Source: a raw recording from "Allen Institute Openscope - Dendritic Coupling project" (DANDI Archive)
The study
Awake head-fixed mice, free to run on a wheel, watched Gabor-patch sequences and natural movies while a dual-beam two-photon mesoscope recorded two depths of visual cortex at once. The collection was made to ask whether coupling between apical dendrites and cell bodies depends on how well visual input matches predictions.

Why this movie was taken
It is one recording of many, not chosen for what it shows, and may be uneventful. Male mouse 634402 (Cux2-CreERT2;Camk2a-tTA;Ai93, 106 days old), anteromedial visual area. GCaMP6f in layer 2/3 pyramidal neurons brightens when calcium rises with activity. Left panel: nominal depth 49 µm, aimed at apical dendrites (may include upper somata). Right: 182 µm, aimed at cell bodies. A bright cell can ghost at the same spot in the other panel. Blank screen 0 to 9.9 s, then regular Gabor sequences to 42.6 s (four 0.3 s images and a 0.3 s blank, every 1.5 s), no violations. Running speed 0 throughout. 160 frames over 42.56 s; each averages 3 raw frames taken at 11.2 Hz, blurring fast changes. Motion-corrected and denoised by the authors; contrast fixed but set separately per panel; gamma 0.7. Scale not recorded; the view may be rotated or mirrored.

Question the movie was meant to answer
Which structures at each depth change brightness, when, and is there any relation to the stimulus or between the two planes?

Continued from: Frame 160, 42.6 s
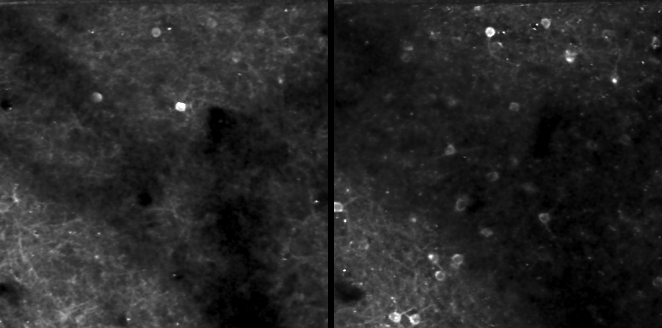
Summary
Layer 2/3 pyramidal neurons collect feedforward and local input near their cell bodies and long-range input on apical tufts. Spikes and local dendritic events admit calcium, which brightens GCaMP6f until it is extruded.

Activity was sparse throughout, while the mouse sat still. Before any stimulus, long deep processes and a shallow edge process flashed at 1.9 s, thin shallow processes flared near 5.4 and 8.0 s, and paired deep somata near 7.0 and 8.3 s. During the Gabor sequences, the long deep processes flashed for about half a second at 11.0, 12.3, 13.9, 16.9, 21.4, 33.5 and 34.8 s, with the shallow edge process. Scattered shallow processes flared near 10.4, 13.7, 15.0, 16.3, 28.4, 31.6 and 39.9 s, mostly clearing within about a second. One deep cell in a cluster burst at 16.9 and again at 33.5 s; other deep cells brightened at 14.7, 32.7 and 35.1 s. At 38.0 s a far-edge soma and many shallow processes brightened together; the processes were near baseline by 38.5 s and the soma by 39.9 s. The network ended quiet.

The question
The movie answers much of this. Thin shallow processes and a few deep somata or dendrites change briefly at scattered sites while most neuropil holds steady. Most sites show no stimulus locking, but the long deep processes do: all seven of their clear flashes during the stimulus fell about 0.9 to 1.1 s into the 1.5 s cycle, far tighter than random timing would give. The cluster cell's two bursts and the 38.0 s flare share that phase. The response is unreliable, absent from about two thirds of sequences, and similar flashes occurred before a blank screen, so the stimulus is not required. Weak responses could be missed: in this mouse line, many single spikes go undetected even at high resolution (PMC8060029). One recording without violations cannot test prediction.

Several events join the planes. The deep processes and the shallow edge process repeat together. The short shallow process flared with a deep spot beneath it four times, too strong for a ghost. At 38.0 s the shallow processes lay away from the soma. Rounded shallow matches of deep cells (32.7, 35.1 s) are probably ghosts. No connection was traced, so one cell's dendrites and shared input both fit.

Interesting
First, the late-sequence flashes suggest a tuned response to the third or fourth image. In a related Gabor study, patch locations were fixed within a session and mean orientation varied between sequences (PMC10860604), which could explain why only some sequences worked. The corresponding corner of the same field, recorded a day earlier, also flashed at a restricted, though later, phase. I am fairly confident of the timing, less of the cause, since an intrinsic rhythm could contribute. Many more repeats, sorted by orientation and including omitted images, would test it.

Second, what is probably one short shallow process flared near 8.0, 10.4, 16.3 and 31.6 s, each time with the deep spot beneath it, with and without a stimulus. It is most simply one dendrite crossing both depths. I am confident of the repetition, moderately of the shared dendrite. Sparse labelling with a structural stack would trace it, and faster imaging would show which depth leads. In layer 5, almost all tuft events also appear in the soma (PMC6974354); whether layer 2/3 behaves the same is what such pairs could show.

Third, a few somata stay bright throughout, yet one still brightened further at 32.7 s. High expression or raised resting calcium could explain this; the persistence is clear, the cause is not. Fluorescence-lifetime imaging with a calcium sensor suited to it would measure resting calcium independently of expression, and later histology would show sensor level and nuclear filling.

